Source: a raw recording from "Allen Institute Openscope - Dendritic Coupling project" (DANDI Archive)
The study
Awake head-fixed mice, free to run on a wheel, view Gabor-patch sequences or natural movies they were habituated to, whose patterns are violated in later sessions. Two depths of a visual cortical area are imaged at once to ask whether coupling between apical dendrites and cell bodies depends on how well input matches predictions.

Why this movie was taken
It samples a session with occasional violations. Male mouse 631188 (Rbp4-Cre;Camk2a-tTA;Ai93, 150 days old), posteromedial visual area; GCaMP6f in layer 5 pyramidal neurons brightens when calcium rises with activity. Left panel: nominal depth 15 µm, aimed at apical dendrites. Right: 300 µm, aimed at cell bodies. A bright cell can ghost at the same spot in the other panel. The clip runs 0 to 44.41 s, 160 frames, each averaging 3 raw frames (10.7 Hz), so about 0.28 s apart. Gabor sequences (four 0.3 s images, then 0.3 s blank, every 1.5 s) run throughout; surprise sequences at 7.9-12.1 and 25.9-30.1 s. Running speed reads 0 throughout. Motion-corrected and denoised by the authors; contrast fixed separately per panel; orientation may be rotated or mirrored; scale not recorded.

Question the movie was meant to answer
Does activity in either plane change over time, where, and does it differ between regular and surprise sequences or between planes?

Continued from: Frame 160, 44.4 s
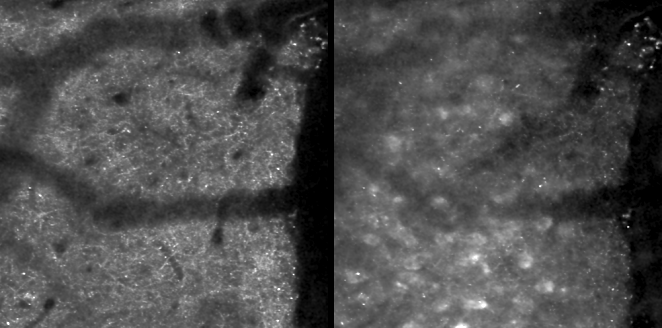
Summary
Layer 5 pyramidal neurons have deep cell bodies and superficial apical tufts; in cortex generally, these compartments receive partly different inputs and can influence each other electrically. Here GCaMP6f showed two kinds of activity. Single somata and tuft branches gave sparse calcium rises, usually fading within about a second, as when short spike bursts or dendritic events end and calcium is cleared: the upper-edge soma at 3.9 and 30.7 s, the wedge-shaped cell at 5.9 s, a trio at 7.0 s, and single cells at 8.9, 26.5, 28.2 and 44.1 s. Beneath them, the diffuse signal of both planes rose and fell together by roughly 5 to 15%, as at 4.7, 17.9, 21.2, 36.6, 38.8, 39.7 and 42.5 s, mostly for under a second; the longest rise ran from 12.3 to about 15 s. Stable spots at the field margin did not follow it, so it is not a change of illumination. Neuropil signal sums many processes (PMC5519560), so this probably reflects shared population activity in a mouse sitting still. Scattered tuft flares clustered at 17.9 and 30.4 to 31.0 s.

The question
Partly. Activity changes over time in both planes, as local bursts and as shared rises. Neither follows the 1.5 s sequence. No consistent surprise-regular difference appears: the surprise blocks held single somatic bursts (8.9, 26.5, 28.2 s), one superficial dendrite (9.2 to 9.5 s) and only a small shared rise (28.8 s), and were if anything quieter than average, but other stretches were as quiet and another session of this mouse did not show it. A long shared rise followed the first block and a short one with many tuft flares the second, yet comparable rises came during regular images. Between planes, the diffuse signal moves almost in parallel, except that the 7.0 s event was mainly deep. Some somata had a superficial partner away from their own position (7.3, 12.6, 30.4, 32.7, 42.5 s), whereas others, such as the 28.2 s cell, had none. Two blocks in one clip cannot exclude selective or weak responses.

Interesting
1. Three somata have superficial partners that are not ghosts. A short process above the main vessel brightened with all three bursts of the left soma (7.3, 12.6 to 12.8, 42.5 s); the upper-edge process shared that soma's two largest events (3.9, 30.4 s) but also gave small rises without it (19.8, 42.5 s); the radiating dendrite and a far-left soma rose together at 32.4 to 32.7 s. Each may be one neuron coupled by backpropagating or dendritic spikes, as reported for primary visual cortex, where nearly all tuft events also appear in the soma but many somatic events do not reach the tuft (PMC6974354). Confidence is moderate for the first, low to moderate for the others. Correlating full-session traces and tracing dendrites through a depth stack would test it.

2. The lower-left spot holds two sources. The flare was mainly superficial at 17.9, 34.9 and 39.7 s, mainly deep at 36.6 s and similar in both at 5.0 s. Bleed-through runs both ways, so overlapping signals cannot be read as coupling without separating them. Confidence is moderate; imaging each plane alone would settle it.

3. The wedge-shaped cell's process rose and fell faster than its soma at 5.6 to 6.4 s. Faster calcium dynamics in a thin process explain both; dendritic initiation would explain only the early rise. Confidence is low at this frame rate; fast line scans or voltage imaging could establish order.

